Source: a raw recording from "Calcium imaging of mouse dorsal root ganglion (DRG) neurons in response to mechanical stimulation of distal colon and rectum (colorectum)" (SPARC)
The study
The authors removed mouse colorectum with its spinal nerves and DRGs (T12 to S1), kept them in 32–34°C Krebs solution, and imaged whole ganglia while stimulating the attached colorectum mechanically (distension, mucosal shear) and then chemically. The aim was to characterise colorectal sensory neurons and map where they lie among the ganglia.

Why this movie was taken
It is one of many recordings, not chosen for what it shows. It films the L6 DRG of mouse 20201006 (saline group; sex and age not given) during graded colorectal distension, steps from 15 to 60 mmHg according to the record. VGLUT2 sensory neurons express GCaMP6f, brighter when calcium rises. Only a small share of a ganglion's neurons serve the colon. "Lyr3" probably means a third focal layer; Lyr1 and Lyr2 files also exist. Left: widefield fluorescence, reduced in size. Right: same field, aligned, showing local rise over baseline relative to surroundings (black none, white 8%), lightly smoothed; it hides whole-field changes, and movement, focus shifts or debris can light it up. One frame in 7 of 1225 was kept (175), so brief events may be missed. Stimulus onsets, frame times and scale are unknown; complete recordings last about 30–35 s.

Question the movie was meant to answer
Do any neurons in this ganglion change their calcium signal during colorectal distension, and if so, which ones, when and how?

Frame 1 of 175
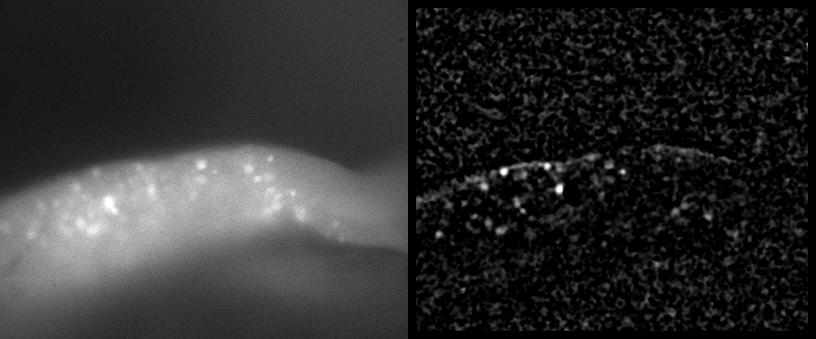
The L6 dorsal root ganglion holds the cell bodies of sensory neurons, each with one axon that splits into a branch to the periphery and a branch to the spinal cord. A small minority send the peripheral branch to the colorectum. In such afferents, stretch of the gut wall opens mechanically gated channels at the endings, and the resulting spikes travel toward the cord and can also invade the soma. There they open voltage-gated calcium channels, so GCaMP6f brightens quickly and then fades over roughly a second as calcium is cleared. Graded distension asks which somata are recruited, and whether they behave like low-threshold or high-threshold, transient or sustained afferents.

At the start, dozens of round somata stand out from the ganglion's diffuse glow, in a large cluster in its body and a smaller one near the tapering end. Their steady brightness reflects GCaMP expression, depth and resting calcium together, so a bright cell is not necessarily active. A few somata already sit above baseline, but the ganglion's outline lights up with them, which points to a small displacement or focus difference. Some may be firing spontaneously, but one frame cannot show that, and no distension response can be claimed yet.

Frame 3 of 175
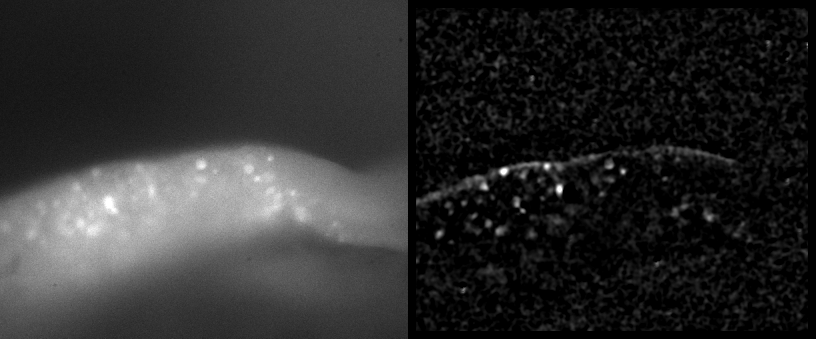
No neuron has started a new response. The same somata stay raised above baseline, most clearly three in the main cluster, two of them right at the ganglion's edge, and none visibly rises or decays. If the recording has the usual length, this interval lasts only about 0.4 s. A single brief burst just before the start should have begun to fade as calcium was pumped out and GCaMP6f released it, though so short a wait does not exclude a slow decay or steady firing that keeps calcium high.

The ganglion's rim remains lit along with them, and it carries no signal that should follow spiking. That strengthens the earlier reading that much of this pattern comes from the tissue sitting slightly displaced or at a different focus from baseline. Additional faint somata emerge mainly because the background is quieter, so they are not evidence of recruitment. These cells cannot yet be linked to colorectal distension.

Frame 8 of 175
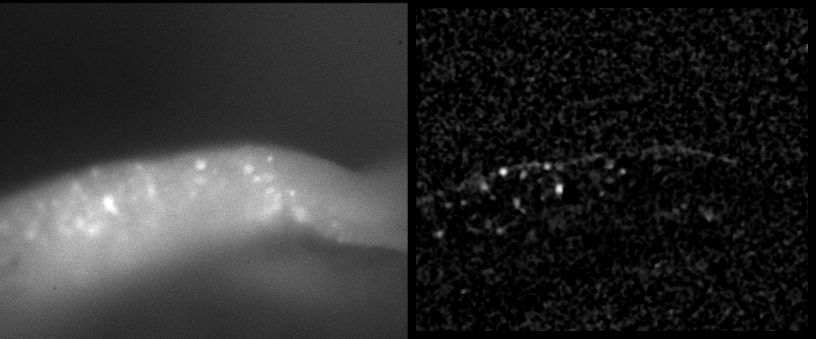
No neuron begins a new calcium response here, but the ganglion itself starts to move. It lies still through frame 6 and is carried away from its starting position by frame 8. The raised somata in both clusters and the rim dim together as their focus changes. Calcium clearance would make each neuron decay from its own burst and would not dim the rim, so this is not the end of shared firing. A pull passed along the nerve from a filling colorectum is a plausible cause. In an earlier description of this kind of preparation, pressure is applied in 5 s steps (PMC6513768), so this could be the start of one.

Two somata stay clearly above baseline, one at the edge and one just inside the main cluster. If the recording has the usual length, they have now been raised for over a second, which would fit continuing firing or a slowly changing calcium level. The inner one borders a dark patch, a site lying below its own display baseline. Neither soma shows an onset that could be linked to colorectal distension.

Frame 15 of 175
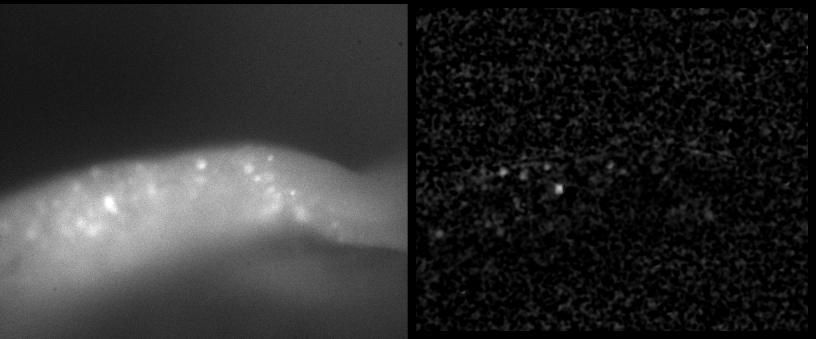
One neuron begins to load calcium just after the ganglion shifts. The soma touching the inner raised cell is level with its surroundings in the plain fluorescence until frame 8. From frame 9 it climbs steadily, and by frame 15 it stands about half as far above the tissue as its neighbour. If the recording has the usual length, this onset follows the start of the movement by only 0.2–0.4 s and the climb has lasted over a second. The normalised view shows it only as a dark patch filling in, because the cell is still below its own baseline. Repeated spikes adding calcium faster than it is cleared would fit a stretch-sensitive afferent firing from the start of a pressure step.

The ganglion finishes its shift by frame 11 and then lies still while the soma keeps rising, so focus alone cannot explain the climb. The other raised somata weaken together with the rim, mostly as the tissue moves, and the edge soma among them loses its case as a continuously firing neuron. The inner soma declines only a little. It has stayed raised for about 3 s, longer than a single brief burst should last, but without a visible onset it cannot be called distension-sensitive.

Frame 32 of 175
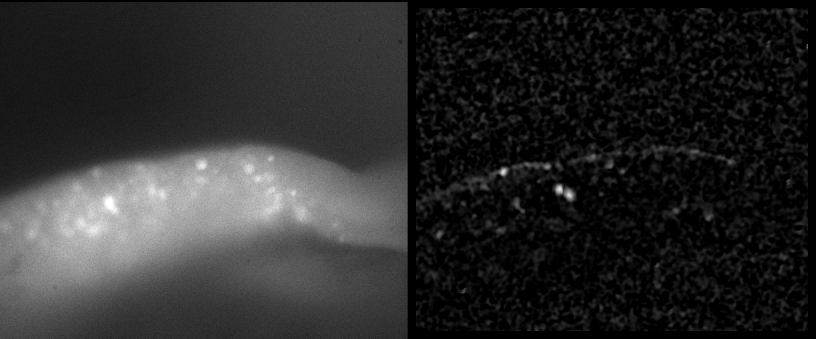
The neuron touching the persistently raised cell keeps loading calcium throughout a period when the ganglion lies still. It crosses its display baseline around frame 19, appears faintly by 21 and matches its neighbour by about frame 30. In the plain fluorescence this continues the climb that began at frame 9, fast at first and slower after about frame 20. If the recording has the usual length, the whole rise lasts almost 5 s, about as long as one pressure step in this kind of preparation (PMC6513768). Steady spiking under a held stretch, with calcium entry slowly coming into balance with clearance, would explain that shape. The close timing between the ganglion's shift and the start of the climb favours distension over spontaneous firing, although the pressure itself was not recorded.

The inner soma stays raised with little change. At frame 32 the rim and an edge soma light up abruptly as the ganglion swings part of the way back toward its starting position. That is probably the gut being released, and not recruitment of more neurons.

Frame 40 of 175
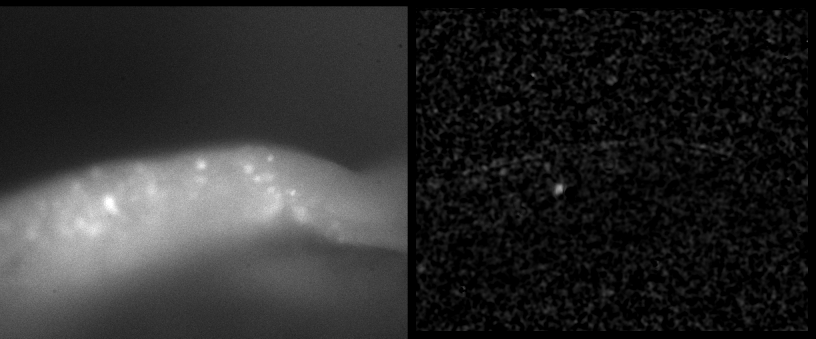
The neuron that had been filling with calcium now begins to clear it, shortly after the ganglion swings back. Its soma peaks at frames 33–34 and falls from 35, about 0.6 s after the swing if the recording has the usual length. It drops below its display baseline by frame 38. In the plain fluorescence it loses only about half its glow by 39, and it remains well above the level from which it first rose. Pumps and buffers have therefore removed part of the load, not all of it. The rim, edge somata and touching cell hold steady through the fall, so movement does not explain it. Falling gut pressure is now the most likely reason for the drop in firing, with adaptation or the end of a spontaneous burst as alternatives.

At frame 40 the ganglion jumps again, further from its starting position than during its first shift. The rim and edge somata fade as they leave that focus. The inner soma weakens in the same frame, so its loss is probably optical. A second, stronger pull from the colorectum would fit this jump.

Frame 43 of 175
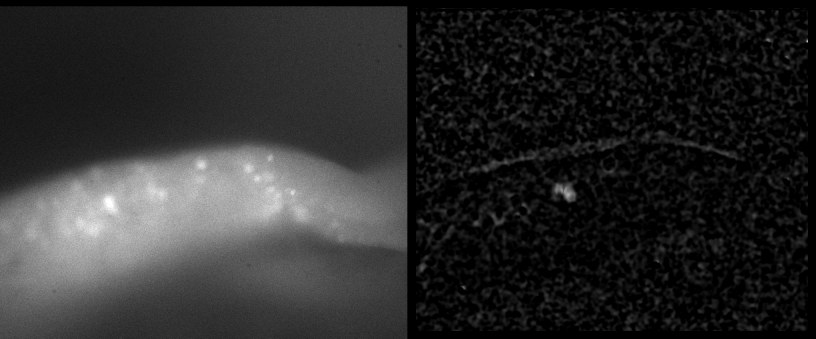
The neuron that had partly cleared its calcium fires again, right after the ganglion's second and larger shift. The soma touching the persistently raised cell turns upward at frame 41, is plainly lit at 42 and is brighter than its neighbour at 43. If the recording has the usual length, the upturn comes about 0.2 s after the jump and this climb takes about 0.6 s. It rises roughly twice as fast as in the opening part of the first response. A denser burst of spikes driven by a stronger stretch would fit, and so would a soma that starts with calcium left over. A repeat response after a repeat movement makes spontaneous bursting less likely.

The ganglion made its jump at frame 40 and now lies still. The changed rim and the partial outlines around other somata are the stable signature of the new position, so movement does not supply this soma's rise. The inner cell stays raised with no clear new response.

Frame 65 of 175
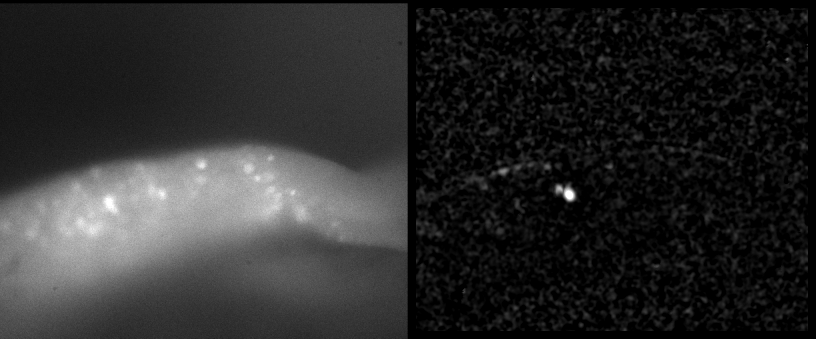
The neuron holds its calcium high for as long as the ganglion is held displaced. Its soma outshines its neighbour by frame 44, reaches a plateau by about 46 and creeps up by only about a tenth through frame 64 in the plain fluorescence, where it is not capped by the display. If the recording has the usual length, the ganglion's held position lasts about 5 s and the plateau fills the last 4 s of it. That is the length of a pressure step in this kind of preparation (PMC6513768). Calcium entry from continuous spiking is probably balancing clearance, as expected of a slowly adapting afferent under held gut pressure.

The ganglion does not move between frames 44 and 64, so the plateau is not a movement effect. At frame 65 it swings back toward its starting position, and edge somata appear with the altered rim. These came up in the same way at the previous swing back, so they report the tissue's position and not recruitment. The touching neighbour stays raised but weaker, with no clear new response.

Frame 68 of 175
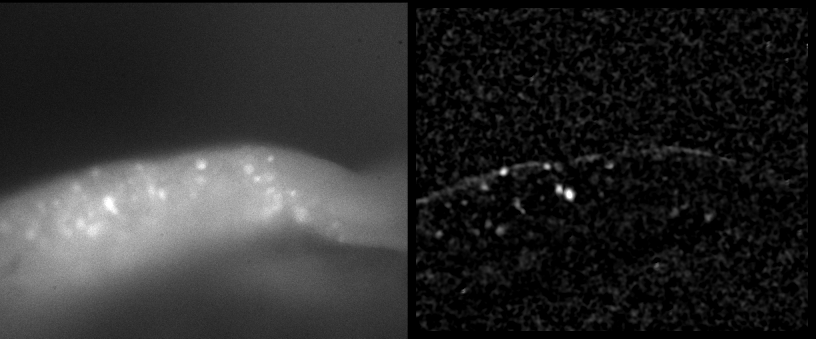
The active neuron is still high just after the ganglion swings back, but its calcium probably begins to fall at the end. In the plain fluorescence the soma brightens by about a tenth as the tissue comes back into focus, then loses about a tenth at frame 68, when its lit area also shrinks. If the recording has the usual length, that turn comes about 0.6 s after the swing, as at the end of the first response. Firing has probably slowed with the release of the gut, although one frame of decline is only suggestive.

The rim, two edge somata and scattered faint somata in both clusters brighten over frames 66 and 67, then hold. Spikes in many somata would not light the ganglion's outline, and the same cells rose at the previous return, so this is the tissue settling near its starting position. The touching neighbour brightens modestly in the same step, which is therefore not evidence of extra firing.

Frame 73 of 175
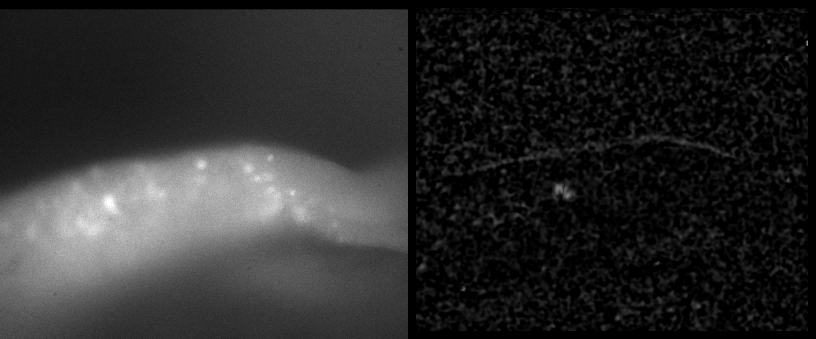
The neuron that held its calcium high now clears part of the load. Its soma dims steadily from frame 69 and falls below its touching neighbour in the normalised view by 71. The rim and the neighbour hold nearly steady through 71, so movement cannot explain this fall. The decline started about 0.6 s after the ganglion swung back, if the recording has the usual length, and by frame 72 the soma has lost about 30% of its peak glow in the plain fluorescence. It stays far above the level from which it first rose. This is the second time that calcium falls soon after a swing back, which fits a slowly adapting afferent losing its stretch better than a burst ending by chance.

At frame 73 the ganglion jumps further from its starting position than in either earlier shift. The edge somata vanish and both touching cells blur with this loss of focus. The jump is probably the start of a third, stronger pressure step, and so not the cause of a calcium fall already under way.

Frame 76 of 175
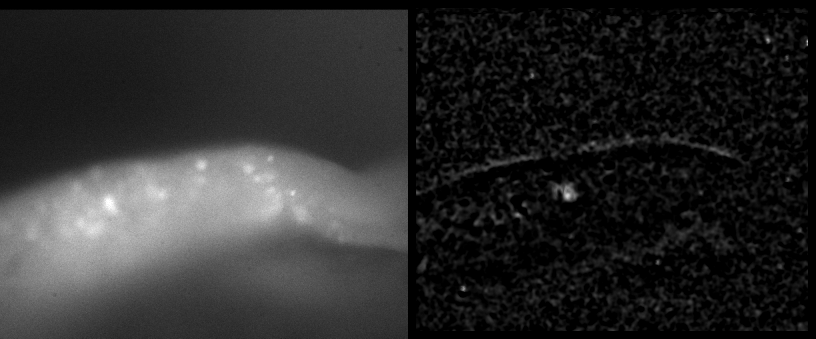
The same neuron takes up calcium for a third time, again directly after a shift of the ganglion. The soma nearer the tapering end is ring-like at frame 74, then fills in and brightens through 75 and 76, while its touching partner does not rise. If the recording has the usual length, the climb starts about 0.4 s after the jump at frame 73. Its position within the pair is unchanged, so this is the cell that fired after both earlier shifts. A repeat at the third and largest displacement so far is hard to explain as spontaneous bursting and fits an afferent driven by distension.

The ganglion reached its new position at frame 73 and has lain almost still since. The strengthened rim, the outlined somata and the dark bands beside them are the optical signature of that position. The soma keeps brightening after they have settled, so focus does not supply the rise. No other neuron is convincingly recruited.

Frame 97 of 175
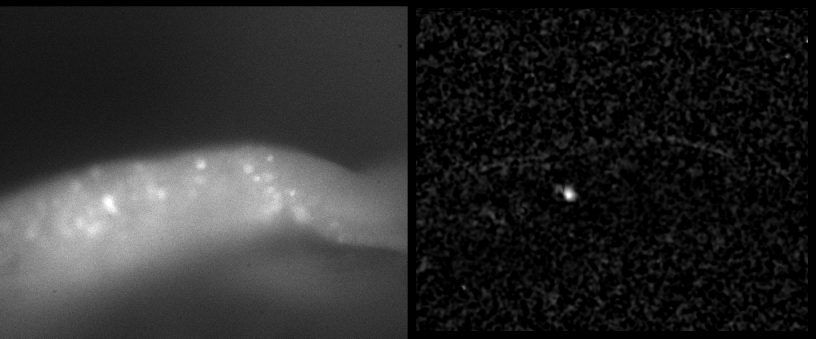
The neuron's third response becomes a plateau with a slight sag. Its soma climbs to a peak around frames 79 to 84, then eases by about a tenth in the plain fluorescence and stays far above the surrounding tissue. If the recording has the usual length, the ganglion is held in this displaced position for almost 5 s, and the soma stays raised throughout. Repeated spikes are probably keeping calcium entry close to clearance, and the sag could be modest adaptation to a held stretch. It also peaks slightly lower than before, though weaker focus in this more displaced position could account for that.

The ganglion lies still until frame 96 and swings back toward its starting position at 97, where the rim nearly vanishes. The soma does not fade with the rim, which separates its calcium from movement. Its partner declines slowly and shows no response, and no other neuron is recruited.

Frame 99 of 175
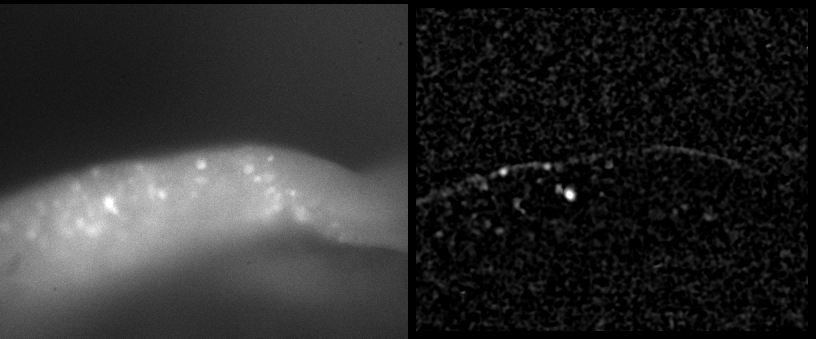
The neuron still holds its calcium high in the first fraction of a second after the ganglion swings back, and no other neuron is convincingly recruited. Its soma becomes brighter and more compact at frame 98 and changes little by 99. The gain arrives with the return toward the starting position, so sharper focus can produce it without extra spikes. After both earlier swings back, calcium stayed high for about half a second before falling, so a soma that is still bright here fits the same pattern of slowing discharge and delayed clearance.

Two edge somata, the weak partner and several faint somata in the main cluster also brighten at frame 98, most of them a little further at 99. The ganglion's rim lights up in step with them, and the same edge somata rose at each previous return. They report the tissue coming back to a familiar focus, probably as the gut is released, and not a set of newly activated afferents.

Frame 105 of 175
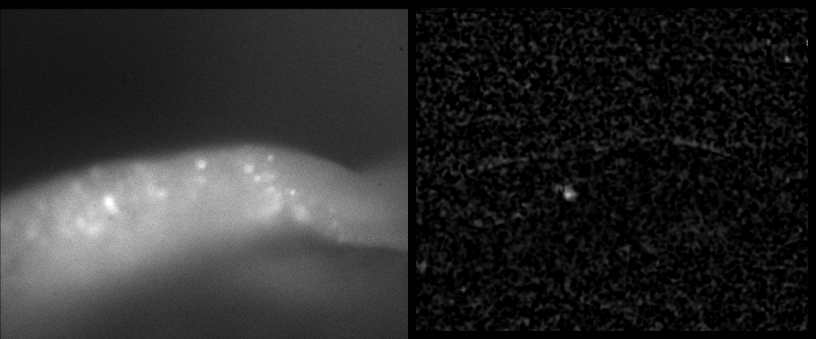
The neuron is now clearing calcium, so its third discharge has probably slowed. Its soma shrinks and dims from frame 100 to 103, while the rim and edge somata hold or strengthen slightly, so the fall belongs to this cell. It begins about 0.6 s after the ganglion swung back at frame 97, if the recording has the usual length, the same delay as after the two earlier returns. In the plain fluorescence it loses only about a quarter of its glow before levelling off at 104. Calcium therefore does not return to its starting level between responses, either because some spikes continue or because the accumulated load clears slowly.

At frame 105 the ganglion jumps away again and blurs, and the edge somata vanish as the rim fades. The active soma's broader, dimmer look in that frame is partly lost focus. Each earlier jump of this kind was followed within half a second by calcium entry, so this is probably the start of a fourth pressure step. The calcium fall before it belongs to the preceding release.

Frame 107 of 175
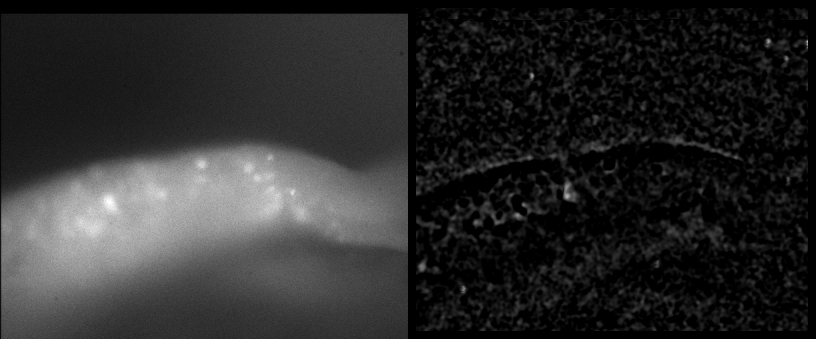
The neuron still holds raised calcium as the ganglion is carried to its furthest position so far, about three and a half times its first displacement. That fits the strongest pressure step. The soma turns wedge-shaped at frame 106 and stays clearly lit through 107. Defocus pulls down its brightness here, so its true calcium may be higher than it looks, and no fresh calcium entry can be separated from the change of focus in these two frames.

Somata across the main cluster drop below baseline and become dark holes with brighter tissue between them, and the rim becomes a bright line with a dark band just inside it. Neurons would not all lose calcium together within about 0.2 s, if the recording has the usual length, and the rim carries no spike-driven signal. The ganglion has moved out of focus, so this is not inhibition. The weak partner is replaced by a dark patch in the same step, so its apparent loss is not by itself evidence that it stopped firing. No new neuron is recruited.

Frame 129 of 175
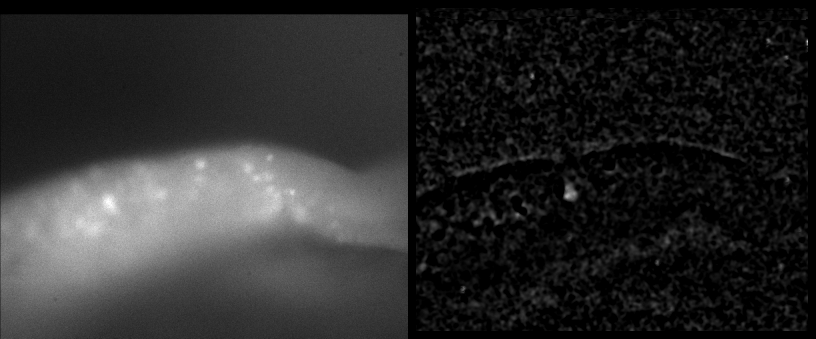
The neuron keeps raised calcium through the longest pull on the ganglion, but its response is weaker and irregular. Its wedge-shaped soma sags to a low around frames 112–114, rises again to about 122 and then holds roughly level to 129. If the recording has the usual length, the second rise takes just under 2 s. The ganglion does not move between frames 107 and 129, so the sag and recovery belong to the cell. Firing that adapts and then partly recovers would fit, as would a gut contraction added to a held pressure.

A larger displacement brings no larger calcium signal: the soma is dimmer than during the third hold. Other somata are also dimmed by the defocus, most by only about a tenth, so part of its drop is probably real. Adaptation, fewer spikes reaching the soma, or a fibre already near its maximum at lower pressure could explain this. The weak partner also continues to decline and does not reappear. No other neuron is recruited, and the softer rim at 129 comes without any real movement of the tissue yet.

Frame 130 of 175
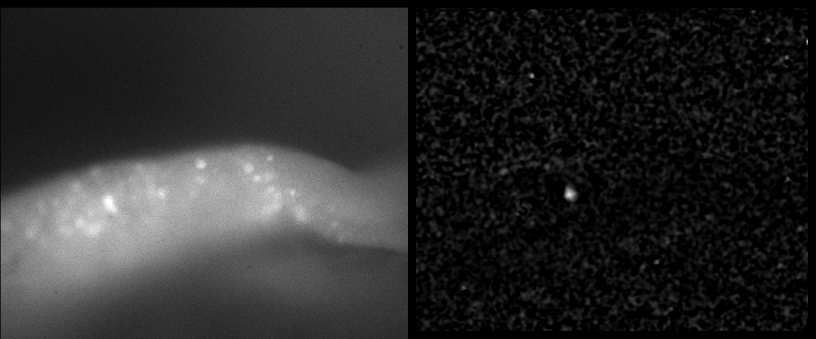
The neuron still holds high calcium at the moment the ganglion is let go. In a single step, about 0.2 s if the recording has the usual length, the tissue swings back about half its displacement. The bright rim with its dark inner band disappears, the hole-like somata melt into the background, and this soma becomes compact and brighter. Many neurons would not recover calcium together that fast, so the earlier reading of those holes as lost focus, not inhibition, is strengthened. The swing closes a held displacement of about 5 s, so the fourth pressure step has probably just ended.

The soma's extra brightness is probably mostly regained focus and does not show faster firing. Its elevation against an almost flat surround, however, cannot be a product of the displacement. Even refocused it is dimmer than at the end of the second and third responses, so this fourth one was probably weaker. Its partner does not reappear with the better focus, so that cell has lost much of its earlier signal.

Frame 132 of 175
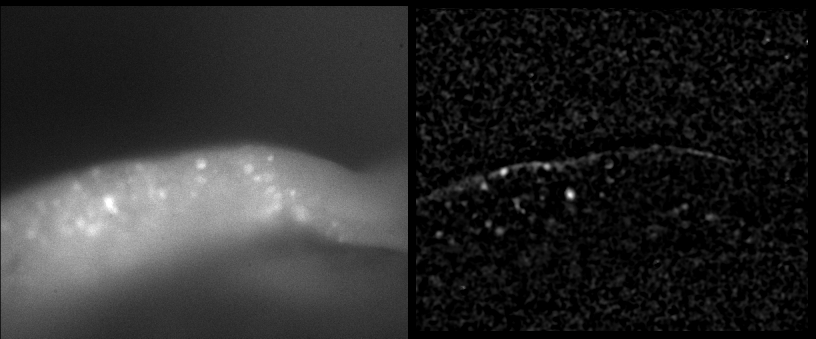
The neuron still holds high calcium just after the release, although its signal may have started to slip by frame 132. Its soma is compact and bright at 131 and slightly weaker at 132. As after the earlier returns, the load should stay high for a fraction of a second before the fall becomes clear, because clearance lags behind the slowing of spikes.

Edge somata and fainter ones in both clusters rise at frame 131 and a little further at 132, and the ganglion's rim lights with them. The tissue barely moves after its large swing at frame 130, so this is the same return completing itself, not a new displacement. The same edge somata came up with the rim at each earlier return, so they are not recruited afferents. The partner, visible at the previous returns, does not clearly reappear in the normalised view now. Since the tissue is back near a familiar focus, its calcium has probably fallen.

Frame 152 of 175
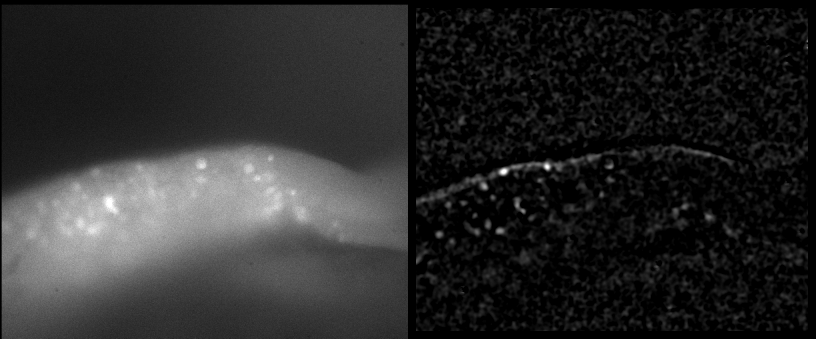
The neuron clears calcium after the release, more slowly than before. Its soma dims through frames 133–137, recovers a little at 138–139, then fades. It sinks toward its display baseline by about 143, but the plain fluorescence shows that it has not emptied: at frame 152 it still holds nearly half the glow it had on release and is still falling. If the recording has the usual length, the late decline halves the signal in about 2.5 s, against roughly 1 s after the first response. A few late spikes, suggested by the small rebound, or slower removal of calcium accumulated over four responses, could explain the slow tail.

The rim and the two edge somata hold or strengthen, and the ganglion only creeps further toward its starting position, so neither lost focus nor a jump explains the fall. The decline again follows a swing back, which favours loss of gut stretch over a burst ending by chance. The partner is still faintly visible beside the darkening cell in the plain fluorescence, so overlap was not hiding a strong signal.

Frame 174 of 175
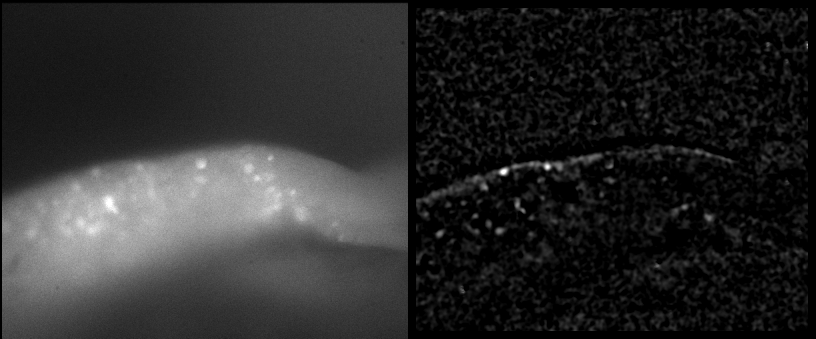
The neuron goes on clearing its calcium until it is almost back at its starting level. The normalised view shows nothing here, because the cell is below its display baseline, but in the plain fluorescence its glow above the tissue falls by more than half between frames 153 and 174. If the recording has the usual length, the whole decline after the last release takes about 9 s. No new rise interrupts it in this interval, and the ganglion makes no further jump. Silence when no pull is visible, after four responses that each accompanied one, is what a distension-driven afferent would show.

Its touching partner remains as a dim elongated soma, at about half the brightness it had at the start. Most other somata have changed by about a tenth or less, so bleaching or focus alone does not explain that loss. The curved bright trace elsewhere in the cluster is another soma whose signal follows the ganglion's position, as do the two edge somata and the rim. The tissue drifts slightly closer to its starting position. No other neuron begins a convincing response.

